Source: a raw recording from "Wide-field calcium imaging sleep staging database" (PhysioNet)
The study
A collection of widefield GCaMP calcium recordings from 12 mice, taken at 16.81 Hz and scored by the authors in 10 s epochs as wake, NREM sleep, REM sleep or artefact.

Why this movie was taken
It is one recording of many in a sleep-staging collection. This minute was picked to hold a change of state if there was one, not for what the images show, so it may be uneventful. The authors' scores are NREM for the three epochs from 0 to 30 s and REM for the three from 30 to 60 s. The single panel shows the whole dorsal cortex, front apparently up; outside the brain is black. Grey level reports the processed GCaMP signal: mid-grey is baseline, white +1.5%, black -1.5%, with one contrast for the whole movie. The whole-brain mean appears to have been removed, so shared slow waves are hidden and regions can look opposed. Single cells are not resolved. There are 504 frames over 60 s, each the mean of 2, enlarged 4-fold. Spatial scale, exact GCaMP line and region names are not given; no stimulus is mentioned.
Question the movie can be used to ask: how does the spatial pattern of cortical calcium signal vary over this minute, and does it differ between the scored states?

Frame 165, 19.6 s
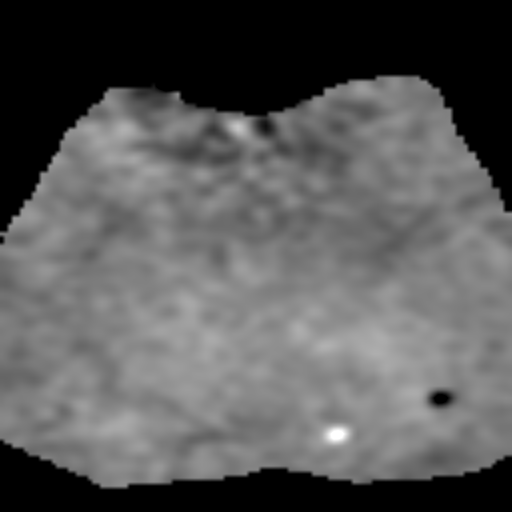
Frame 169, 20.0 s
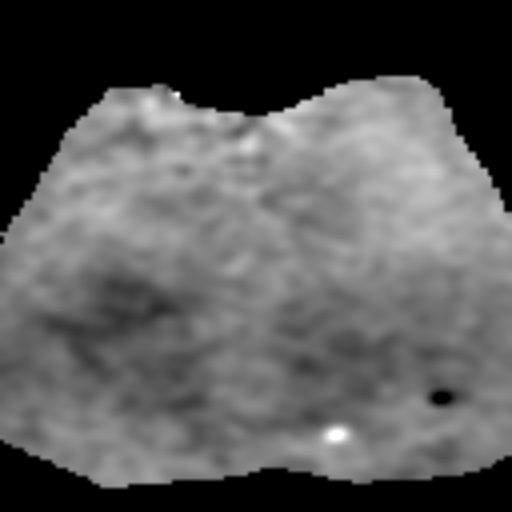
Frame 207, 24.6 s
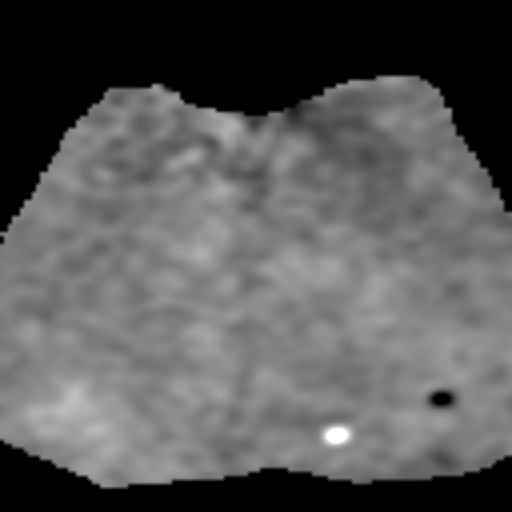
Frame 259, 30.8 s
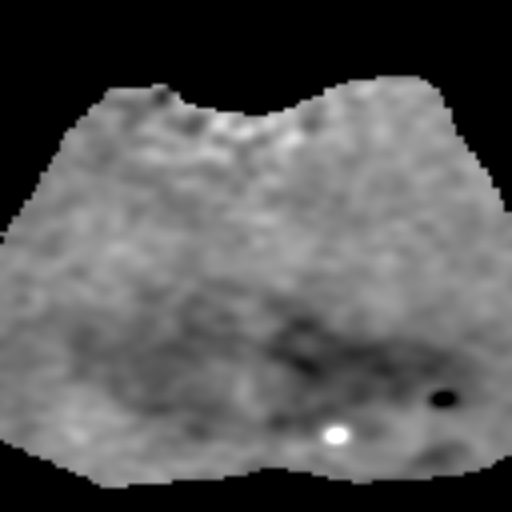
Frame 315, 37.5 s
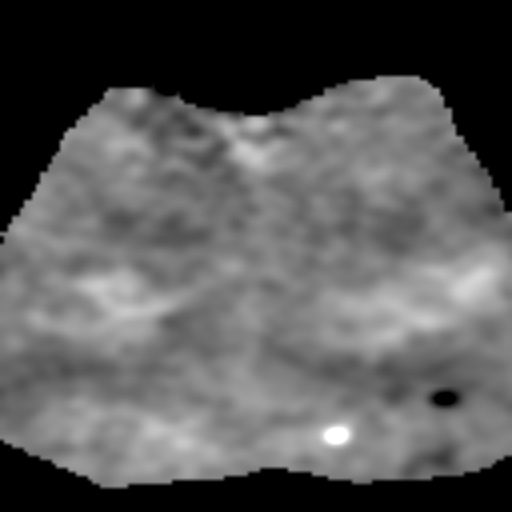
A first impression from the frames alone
Parietal patches invert about 4.5 s before the scored REM boundary. The patches that form the NREM trough, still very low at 22.2 s, cross baseline near 25.4 s and are clearly raised on both sides at 27.3 and 29.0 s, all within epochs scored NREM. The notes put the peak at +0.6 to +0.9%. Other mouse work reports REM-like cortical maps in late NREM (PMC9653484), so this cortex may enter a transition layout before the animal is scored REM. Inference: an intermediate state, or a slow blood change ahead of REM. Scoring in 10 s steps limits the timing claim.

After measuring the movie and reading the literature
Sleeping mouse cortex flips early, a known switch
In one recording, two matching patches near the back of a mouse's cortex brightened relative to the rest about 4.5 seconds before the scored start of dream sleep, but similar flips in the same mouse were not followed by dream sleep and a close pattern is already published.

Two tests that the 'before REM' claim needs cannot be run: aligning many NREM-to-REM boundaries to EEG, and a blood or GFP control. This is one boundary in one mouse; 0 of 5 other opened movies contains another.

What is seen: the left parietal patch goes from -0.94% at 22.3 s to +0.76% at 27.3 s, crossing zero near 25.5 s; the right rises by less, from about zero to +0.35%. Centres agree at 25.5 s. The left step is the largest in any tile of the minute and exceeds NREM surrogates. The left sign change survives front and posterior references; the right one does not survive the posterior reference. It is not display, saturation or the faulty spots.

What it means: the change is a switch of the whole map along a front/back axis. It matches this mouse's REM-minus-wake map in fc8 at r=0.88, equally with the patches removed. Counting with one rule, 3 flips start in scored NREM (main, fc3, fc4) and 1 of 3 is followed by REM. So the first reader's refutation is met for occurrence. It is not fully met for size: the left 4 s step is about twice fc3's largest in NREM, but 0.74 versus 0.53 and 0.56 by the common rule. Map correlations are weak evidence alone, since 5-13% of arbitrary window pairs exceed 0.8. After the scored boundary the map reverted at 30-36 s and turned REM-like again as posterior cortex rose near 37 s; the patches stayed up, then fell below zero at 48-50 s in REM.

The 4.5 s lead carries little weight. NREM-type calcium fluctuations fade at 27-31 s depending on band and region, and EEG experts' midpoints for this transition span 11 s (PMC13474266).

Could processing produce it? Averaging two frames blurs by only about 0.1 s. The authors' temporal filtering is unknown and could smear onset. Mean removal makes all levels relative. The minute was chosen for its state change, so one event is no rate. A vascular share is possible given recurring strand-like texture, though the final rise, 0.3-1.3 s, is quick (PMC7758068).

The nearest paper, PMC9653484, already reports NREM alternating between REM-like and opposing maps, with REM-like maps growing over 20 s before REM. Left as new is only the order, parietal before occipital, seen once. Ms5 and Ms10 REM maps look different by eye, which speaks against a general rule. Neural cause and link to REM entry are inference.

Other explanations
1. REM or pre-REM had already begun and the 10 s score lags: about 0.45, compatible with the main reading. For: 0.5-2 Hz power outside the patches changes at 27 s, 1-3.5 Hz at 29 s; inside the patches 31 s. Against: the power fall follows the flip by 1.5-5 s, and power surges at 24-26 s (partly the step itself). Calcium power is only a stand-in for EEG. Expert NREM-to-REM midpoints span 11.2 s (PMC13474266), so 4.5 s is within scoring uncertainty.
2. A distinct parietal-first stage of REM entry: about 0.08. For: posterior visual/retrosplenial signal stays within its NREM range until about 36-38 s; the 25.5-30 s map matches 50-60 s poorly (r=-0.09 at 25.5-27 s, 0.19 at 27-30 s). Against: one event; step map equals the REM axis without the patches; 2 of 3 NREM flips had no REM.
3. Blood-volume change as main cause: about 0.15. For: fine strand-like texture recurs in flips (fine r 0.74-0.81 with the 20-24 to 27-30 s step). Against: the final rise is 0.3-1.3 s (but about 3 s with the longer fit), faster than arteriole dilation over about a minute into REM (PMC7758068).
4. Whole-brain mean removal: the patch rise may be a fall elsewhere. Cannot be excluded for absolute sign; the left sign change survives two local references, the right does not survive the posterior one.
5. Noise, display or pixel artefact: below 0.02.

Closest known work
PMC9653484 (opened passages), nearest: Thy1-GCaMP6s widefield with global signal removed. NREM alternates between REM-like and opponent maps (r>0.4 / <-0.4); REM-like maps rise linearly over the 20 s before REM (the Fig. 6a caption describes this; not viewed) and are also more common before microarousals. Same: REM-like map in late NREM, also without REM. Differs: theirs is occipital/retrosplenial; here lateral parietal/posterior somatosensory patches rise first and the occipital rise comes at about 37 s. They report somatosensory cortex more active in NREM. Left as new: only that regional order, n=1.
PMC13474266 (opened): NREM-to-REM transitions slowest (3.57 s), expert midpoint range 11.2 s; EEG/EMG only.
PMC7758068 (opened passages): arterioles from about 20 to 40% dilation over about a minute into REM; no cortex-wide flip.
PMC7567828, PMC5298853, PMC13270127: search abstracts only, not opened.

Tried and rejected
Pixel baseline jump: rejected; spot A jumps near 8 and 18 s. Ordinary fluctuation of the preceding NREM in this trace: rejected by surrogates. Raised patches simply mark REM: rejected, negative at 48-50 s in REM. Patch-only event: rejected, map match unchanged at 0.88 without the patch band. Map correlation alone as proof of the same event: rejected, |r|>0.8 in 5-13% of arbitrary pairs. Fast-power fall as REM onset: 27-31 s by band and region, uninformative at 3-4 Hz (45 s), a proxy only. First report's 'two flips in fc3 NREM' narrowed to one by the common rule. First script failed on a missing module.

